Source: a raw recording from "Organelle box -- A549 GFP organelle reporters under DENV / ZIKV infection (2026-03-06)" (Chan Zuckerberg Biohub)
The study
Live A549 human lung adenocarcinoma cells, each well carrying one GFP-tagged organelle marker, were imaged in 3D every 6 h on a spinning-disk confocal, with dengue virus, with Zika virus, or uninfected (two wells).

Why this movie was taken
It is one field of a systematic collection, not chosen for what it shows and possibly uneventful. It comes from dengue well C2 (9 fields with this marker, which may overlap and are not independent replicates); comparison fields are Zika well D2 and uninfected wells A2 and B2. Left: GFP-tagged TOMM70, marking the mitochondrial outer membrane, as a maximum projection that may not span the full cell depth; gamma 0.7, fixed contrast, brightest parts can saturate. Right: label-free phase of the same field, one plane, reconstructed from brightfield. Scale 0.353 µm per pixel. Only 4 frames, at 0, 6, 12 and 18 h after the first; filming began a few hours after virus was added, exact delay and dose not given. No channel reports which cells are infected. Cells can move, divide or detach unseen between frames. Bleaching, drift and focus are uncorrected.

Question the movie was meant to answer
In a well given dengue virus, do the distribution, shape or brightness of the TOMM70-labelled mitochondria, or the cells' number and appearance in phase, change over 18 h, or stay the same?

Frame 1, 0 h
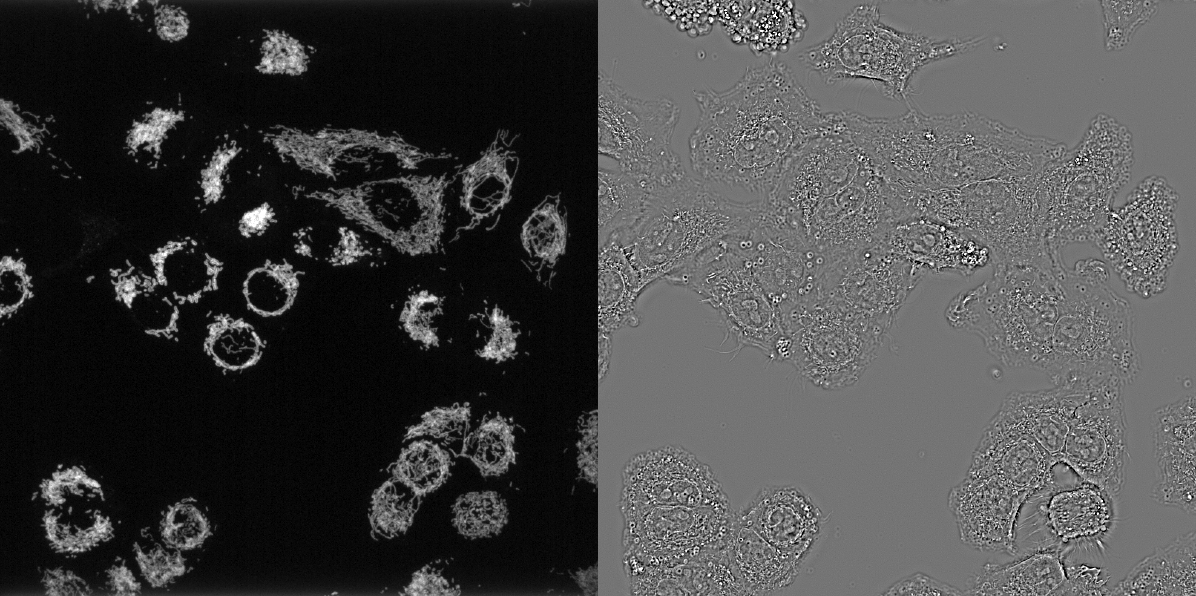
These A549 cells carry GFP on TOMM70, an outer-membrane receptor that takes up proteins made in the cytosol, particularly carrier proteins, for import into mitochondria. The label therefore outlines a network that fission, fusion and transport along microtubules constantly reshape. Dengue virus replicates on ER membranes, which contact mitochondria. In other work it has both elongated mitochondria, by restraining DRP1-driven fission, and fragmented them, by cleaving mitofusins [PMC7785723, PMC4696832], so either direction of change is plausible here.

Most cells are flat, spread and joined in islands, with nuclei and nucleoli visible in phase. Their mitochondria differ widely. A few elongated cells extend long filaments through much of the cytoplasm, whereas many neighbours hold shorter rods and tubules in a ring around the nucleus or massed on one side, leaving much of their periphery empty. The brightest clump belongs to one of two touching nuclei, probably sisters from a recent division; the mitochondria of each are packed on the side facing away from the other, so this is a polarised layout rather than a sign of collapse. At least one spread cell carries almost no label, so its mitochondria cannot be read. Near the lower island, a rounded cell has retraction fibres and mitochondria throughout its body, which fits mitotic rounding or loosening attachment. A granular, blebbed cluster at the upper edge looks stressed, though its mitochondria are still an ordered network.

This variety might reflect early infection, but differences in cell shape, cell cycle or stress could also produce it. Uninfected wells show the same rings, one-sided masses and long networks at this time, so dengue is not needed to explain it.

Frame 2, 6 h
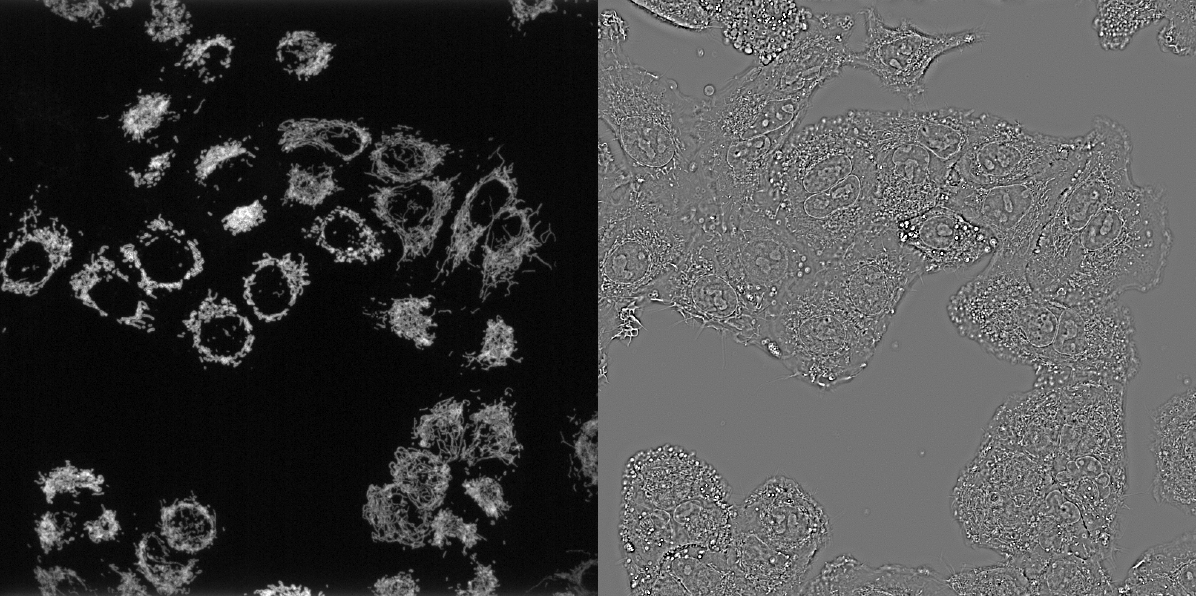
The population is still growing and spreading, with no shared shift toward fragmentation or hyperfusion; cells cover about 67% of the field, up from 59%. The rounded cell beside the lower island is gone; in its place the island has flat cells and two small, neighbouring mitochondrial masses, so it most likely divided, which favours mitotic rounding over detachment. The pair at the right edge of the central island has flattened into a broad sheet, and its long mitochondrial filaments now reach further out, probably following microtubules. The blebbed cluster at the upper edge is spreading too, with intact mitochondria, so it was not simply dying.

The cells with perinuclear rings keep that layout, so it persists for hours. The two smoothest rings have widened from about 16 to 19 µm across, and rods and tubules now fray from their outer edges, but they still enclose almost the whole nucleus. Cell flattening or nuclear growth explains this more simply than new fission, which would have broken the rings up. The mitochondria of the two touching nuclei remain packed on their outer sides; the brighter mass has loosened slightly, with separate rods at its margin. Nearby, the refractile cell remains attached, its short mitochondria now encircling the nucleus. None of this singles out dengue.

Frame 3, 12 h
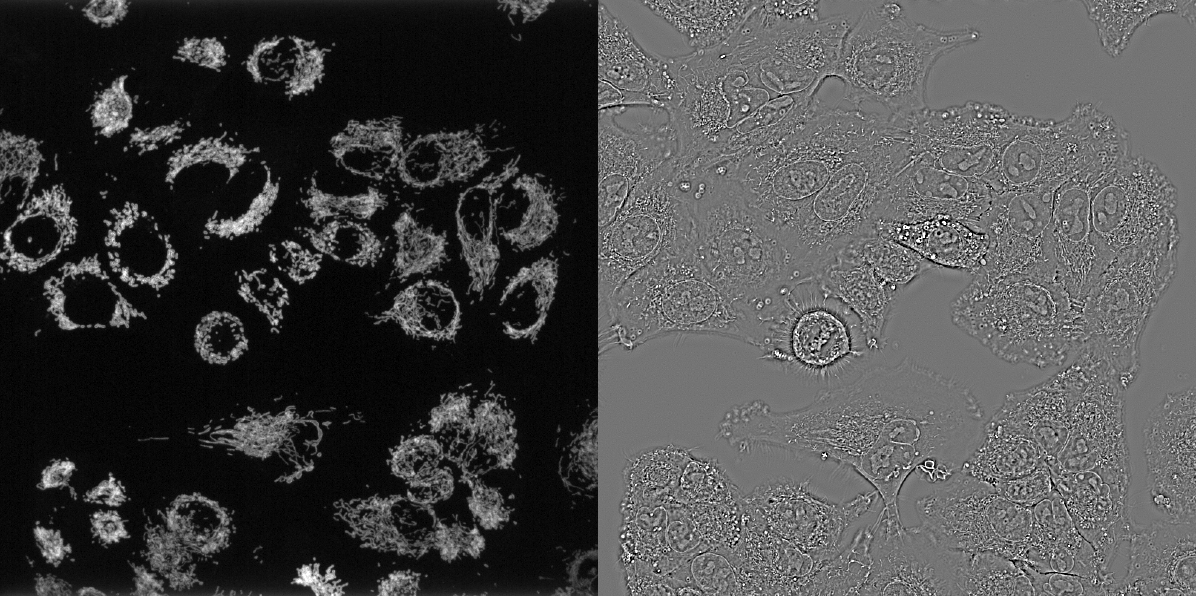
Cells in this dengue-exposed well are still cycling and moving. One perinuclear-ring cell at the lower edge of the central island has become the rounded cell there, which is held by radiating retraction fibres. A bar across its centre looks like chromosomes lined up on a metaphase plate, and short mitochondria surround that clear centre, as expected when the spindle region excludes them. In other cells, mitotic CDK1 phosphorylates DRP1 and promotes its recruitment to mitochondria [PMC8595210], so short mitochondria here need no viral cause; this cell's were also already mostly short. Its ringed neighbour has been replaced by two small adjacent cells with sparse mitochondria, probably daughters, although the division itself was not caught.

A cell with long mitochondrial filaments and a broad lamella now occupies the gap below, still tethered to the lower group by a thin stalk, so it probably crawled out from there. It seems to have two adjoining nuclei, one irregular in outline. The two touching nuclei of the central island are now large, roughly 210 to 240 µm² each, and their mitochondria have spread from dense masses into opposing crescents along the outer sides, so the earlier clump was a reversible arrangement. Other rings persist as short rods, while neighbouring cells keep long networks, so there is still no population-wide change attributable to dengue. The refractile cell survives, its mitochondria still around the nucleus.

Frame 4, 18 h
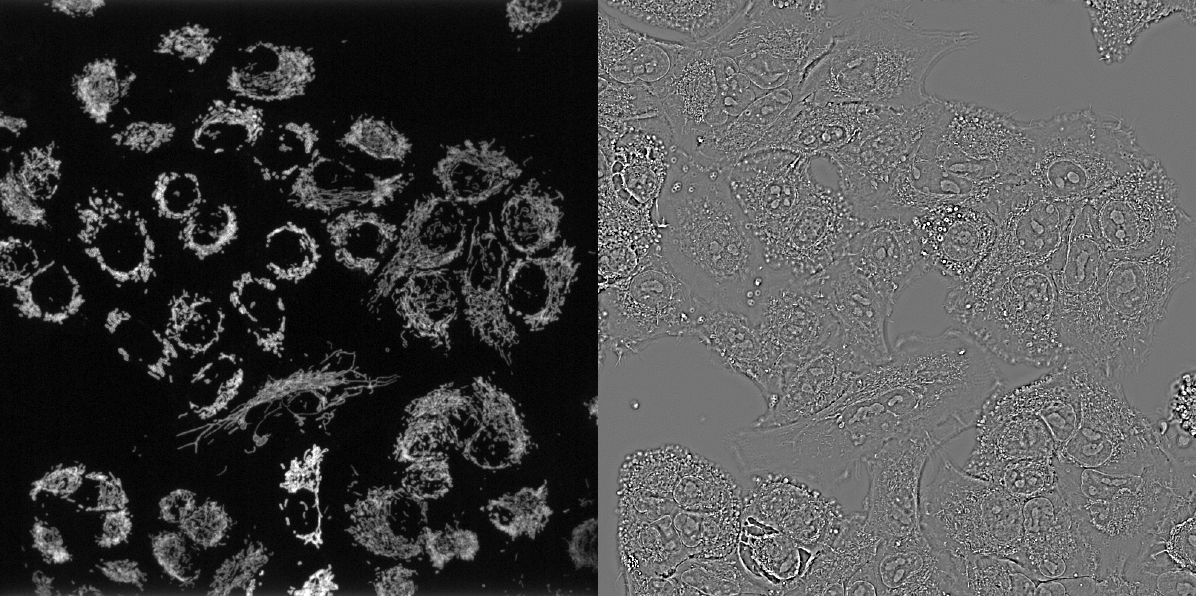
The island has kept growing and closing its gaps, and cells now cover about 80% of the field. The mitotic cell at its lower edge is gone, replaced by flat, nucleated cells with separate perinuclear mitochondria, so it most likely finished dividing. The two large cells with opposing crescents have probably both divided as well: four smaller cells occupy their region, with nuclei of roughly 90 to 130 µm² instead of 210 to 240, two ringed by short rods and the others flanked by them. Near-synchronous division would suit sister cells, although simple contraction of the pair and arrival of two neighbours cannot be excluded. The long-filament cell has stretched until its margin meets the island, its mitochondria now in parallel strands along the cell's long axis, probably following aligned microtubules.

Ring-type cells hold short rods, while cells on the island's right side keep long networks, so the divergence persists without a shared shift. A very TOMM70-bright cell lies below the stretched cell, probably having moved up from, or divided off, bright material at the lower edge, where a similarly bright cell still sits. Uninfected wells contain even brighter cells, so this is probably variable expression of the tag.

A few cells do look unwell: a blebbed, refractile body, probably dying, has appeared at the right edge; a granular, vacuolated group is at the left edge; and a cell in the lower island is ringed by thick, clear-edged gaps, as if shrinking from or enclosed by its neighbours. Granularity has not grown steadily across the population, and uninfected cells are just as granular, so dengue cannot be assigned as the cause.

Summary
TOMM70 receives proteins for import at the mitochondrial outer membrane, so its GFP tag outlines a network shaped by fission, fusion and microtubule transport. Two arrangements coexist from 0 h: long filaments spread through some cells, and short rods or tubules gathered around or beside the nucleus in others. The population keeps growing: cells cover about 59, 67, 75 and 80% of the field at the four times. A rounded cell at 0 h is replaced by flat cells by 6 h. Another, with chromosomes apparently on a metaphase plate and short mitochondria surrounding its centre at 12 h, is replaced by flat, nucleated cells at 18 h. Both probably divided. The smoothest perinuclear rings widen from about 16 to 19 µm by 6 h without breaking up. A bright clump at 0 h belongs to one of two touching nuclei, whose mitochondria lie on opposite outer sides; they spread into crescents by 12 h, and by 18 h four cells with smaller nuclei suggest that both cells divided. Cells on the central island's right side keep long networks, and one stretched cell aligns its filaments at 18 h. A blebbed cluster at 0 h recovers a flat shape, while one probably dying cell appears at 18 h.

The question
The movie answers partly. Mitochondrial layout changes within individual cells, but there is no shared fragmentation, elongation or collapse by 18 h. The average connected mitochondrial length stays near 10 µm. Its size-weighted version falls by about 30%, but it also swings by about a third between frames of an uninfected field, so that is weak evidence. The same measure did register a visible shortening in one Zika field, from about 12 to 7 µm. TOMM70 brightness within mitochondria falls about 4%, against 6 to 10% in three uninfected fields, so no dengue effect shows. Cell number rises through probable division and movement, and cover grows as it does without virus (for example 58 to 84%). In phase, granularity shows no steady rise and matches the uninfected fields; a few cells look vacuolated or dying at 18 h. Rings, one-sided masses and long networks also occur in uninfected wells. Whether some cells here respond to dengue is not answered: infected cells are unmarked, the dose is unknown, and a handful of fields cannot exclude a small or late effect.

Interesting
1. Neighbouring cells tend to share a mitochondrial layout: rings of short rods cluster centrally, long networks to the right. They could be related cells inheriting a state, or cells sharing local density or infection. The probable division of two sister cells within the same 6 h fits kinship. The clustering is fairly clear, its cause unknown. Lineage tracking at 10-minute intervals, followed by dengue-antigen staining of the same cells, could separate these.

2. A very TOMM70-bright cell with clumped mitochondria lies below the stretched cell at 18 h, while a bright cell remains at the lower edge, where bright material sat at 12 h. It moved in or is a daughter. An uninfected well has brighter groups of cells from 0 h, so variable tag expression is the likeliest reason; stress is possible. An independent outer-membrane antibody and a membrane-potential dye would help.

3. At 18 h one lower-island cell is ringed by thick clear gaps and a left-edge group looks vacuolated. Shrinkage, enclosure by a neighbour, or early death are possible. Confidence is low because the phase image is one plane and these cells are few; a Zika field shows ringed cells too, but I saw none as clear in three uninfected fields, too few to call it viral. A membrane dye, a death marker and viral-antigen staining would test this.

